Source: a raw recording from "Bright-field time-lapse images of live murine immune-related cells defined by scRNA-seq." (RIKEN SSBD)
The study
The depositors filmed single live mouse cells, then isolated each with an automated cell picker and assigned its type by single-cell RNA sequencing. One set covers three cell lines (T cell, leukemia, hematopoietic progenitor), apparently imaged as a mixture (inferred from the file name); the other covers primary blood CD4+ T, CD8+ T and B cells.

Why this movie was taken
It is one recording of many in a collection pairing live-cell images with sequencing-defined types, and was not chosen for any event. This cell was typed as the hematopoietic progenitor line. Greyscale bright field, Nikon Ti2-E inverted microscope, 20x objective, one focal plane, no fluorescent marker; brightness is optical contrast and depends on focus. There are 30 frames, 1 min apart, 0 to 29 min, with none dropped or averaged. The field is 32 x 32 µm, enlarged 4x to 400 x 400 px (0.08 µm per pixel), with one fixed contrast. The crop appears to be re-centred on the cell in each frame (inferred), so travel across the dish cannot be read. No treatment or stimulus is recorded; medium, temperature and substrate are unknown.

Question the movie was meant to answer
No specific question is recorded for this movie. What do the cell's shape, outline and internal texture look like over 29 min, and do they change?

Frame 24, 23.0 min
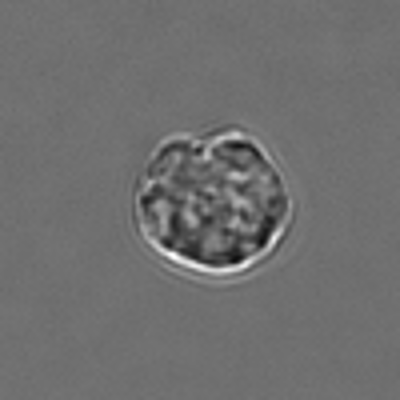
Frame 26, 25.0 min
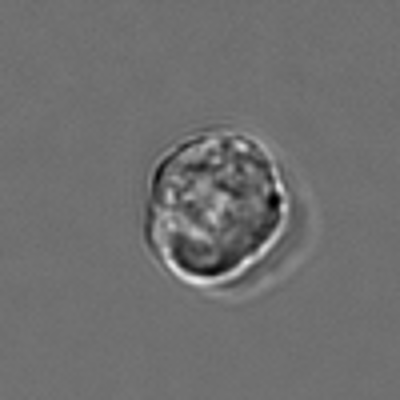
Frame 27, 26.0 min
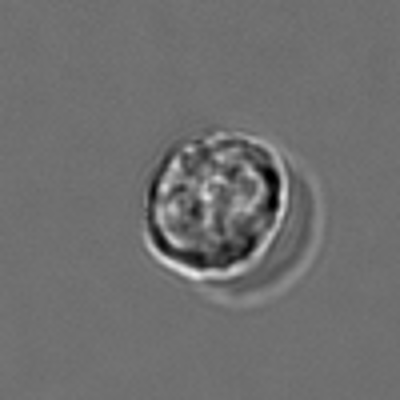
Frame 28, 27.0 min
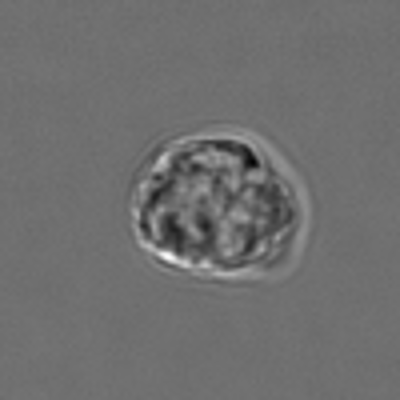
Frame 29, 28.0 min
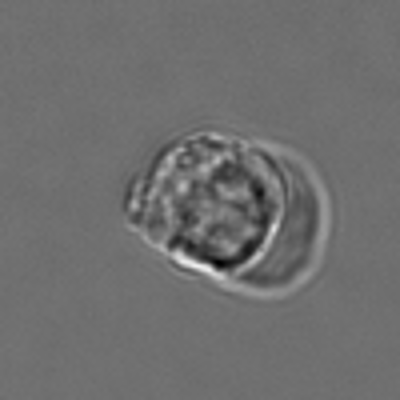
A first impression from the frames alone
Late switch from minute-long lobes to a persistent clear compartment that excludes granules. Seen: until about 22 min the outline changes by notches and granule-filled lobes that mostly last a minute or two. From 23-24 min a clear margin is present in every frame, about 2-3 µm deep at 24 min, 3 µm at 26 min, 1 µm at 27 min, 4 µm at 28 min and 2.7 µm at 29 min. At 26, 28 and 29 min a sharp curved line divides it from the granules. Earlier candidates at 5, 10 and 20 min were shallower or fainter and did not last. Known from other cells: blebs usually form and retract within a minute or two. Inference: the cell has changed mechanical state through cortex detachment, raised pressure or early membrane stress, and is not just continuing its earlier fluctuations. The cause is unknown.

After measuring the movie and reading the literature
A clear blister appears late on one cell
Near the end of this film one blood progenitor cell carries a see-through, granule-poor blister, about 1 to 4 micrometres deep, in six frames a minute apart; a second cell of the same line shows a similar blister that disappears within minutes, so this looks like ordinary cell blistering, and a lasting change was not shown.

The claim of a lasting switch is the weak part. A uniform search for a fainter outer rim finds it clearly in 4 of the 6 late frames and in 0 of 24 earlier ones, with only short arcs at 27 and 29 min. The eye sees it in all six. Two episodes a minute or so apart are therefore possible.

What is seen: until 23 min this progenitor cell is a granular ball whose outline dents and bulges, with granules reaching the edge. From 24 min a faint smooth second outline lies outside the body. The gap is 1.4-2.2 µm at 24 min, 2.5 at 25, 3.5 at 26, poorly defined at 27, 3.7-4.0 at 28 and 2.7 at 29, and fine texture inside is about half that of the body. The outlined area rises from 141 to 158 µm² on average, but only three late frames exceed the earlier maximum, and the leukemia-line cell also grows in outline late. The zone is at the lower left at 24 min, lower right at 25-26 and right at 27-29. Granule texture is unrecognisable after one minute, so whether the cell rolled, a bleb travelled, or new blebs formed cannot be decided.

The likeliest structure is a large organelle-poor bleb or series of blebs. One of three other cells of this line, plate5_76, has a similar clear dome about 3 µm deep at 0-2 min, essentially gone by 3-4 min; because it is present when filming starts, its full lifetime is unknown. The other two show none. So such domes occur in 2 of 4 progenitor-line cells viewed and were reversible in the one that could be followed. That argues against reading them as proof of a new mechanical state, but cannot exclude it. Bleb identity, cortex detachment, pressure and cause are untested.

Could the imaging have produced it? There is no averaging, and a gap of 1.4-4 µm is 4-12 original pixels, too wide for the fourfold enlargement. A single plane could hide an earlier bleb over the body, so onset may be apparent; faint lines at 20 and 23 min fit this. Focus varies, but the dimmest early frames show no displaced outline. Re-centring hides travel and may alter apparent position slightly.

The record has no paper and none was found. The nearest known result is the reversible stable-bleb switch of zebrafish progenitors. What remains new is a label-free sighting in one mouse progenitor-line cell. Faster stacks with membrane, actin and viability labels in many cells would decide it.

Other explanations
1. Bleb already present but above or below the body, brought into profile by rolling: 15-20% for the late onset. For: single plane; position shifts about 100° over 24-27 min; texture decorrelates within 1 min; faint outer lines at 20 and 23 min. Against: 0 of 24 earlier frames have an outer arc of 45° or more.
2. Focus change alone: about 5%. For: rim brightness varies (99.5th percentile 36-97) and is fairly low late (42-67); the left rim contrast inverts at 24 and 29 min. Against: the dim frames 16, 17 and 21 min show no displaced outline, while 25, 26 and 28 min show sharp body rims and the outer line together.
3. Early membrane damage, apoptosis or light/handling stress, as a cause of blebbing: about 10%. For: late onset; thresholded body area is 98-107 µm² at 24-28 min against 105-122 in the better-segmented frames 12-15, 18, 19 and 22 min, a modest fall that also fits fluid moving into a bleb. Against: no fragmentation or loss of granules; the sister cell lost its dome and kept changing shape for 26 min. No viability marker.
4. Stable-bleb or motile front: about 10%. For: the zone is on the right for 27-29 min. Against: depth dips at 27 min, position changes, only six frames, travel unreadable.
5. Actin-filled hyaline pseudopod instead of a bleb: about 10%; unlabelled optics cannot separate them (compare PMC13064307, abstract only).
6. Overlapping cell or debris: under 3%; outer line meets the body tangentially and nothing is seen arriving.
Causes 3 and 4 overlap with the main explanation, so figures do not sum to 100.

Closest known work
Nearest: PMC4328143 (opened): zebrafish progenitors switch stochastically and reversibly from ordinary blebbing to one large stable bleb, also in suspension, with LPA/serum or raised myosin activity. Same: large one-sided rounded protrusion in unattached progenitors. Differs: zebrafish germ-layer cells, stable pear shape, defined stimulus, myosin imaging. Left as new here: only an unlabelled sighting in a mouse haematopoietic progenitor line, without proof of stability.
PMC9337749 (opened): review; some cells keep a leading bleb without retraction. No mouse haematopoietic progenitor line in the passages read.
PMC3989058 (opened): review; bleb initiation, growth, retraction; growing bleb initially lacks F-actin. Mechanism known, other cells.
PMC2808253 (opened): human CCRF-CEM T cells bleb after microtubule loss via RhoA/ROCK; haematopoietic but drug-induced.
PMC13064307 (not opened, abstract): actin-containing hyaline zone in coronin-null Dictyostelium.

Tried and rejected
Two automatic core/clear-zone segmentations labelled granular body as clear on dim-rim frames and were not used before 24 min; a check also gave spurious 7-10 µm gaps from a misplaced centre. Texture tracking to separate rolling from a moving bleb: no better than null. Outer-rim search: kept, but it weakens the six-frame run, under-measures the sister's dome (55° and 1.6 µm at 1 min, 40° and 1.8 µm at 2 min), flags ordinary fringes at 1.4-1.5 µm and gives several textured-cell hits in plate11_50. High-gain views saturated. No passage on bleb lifetimes found, so 'a minute or two' stays unchecked established knowledge. An area change-point test was not run, because frames are not independent.

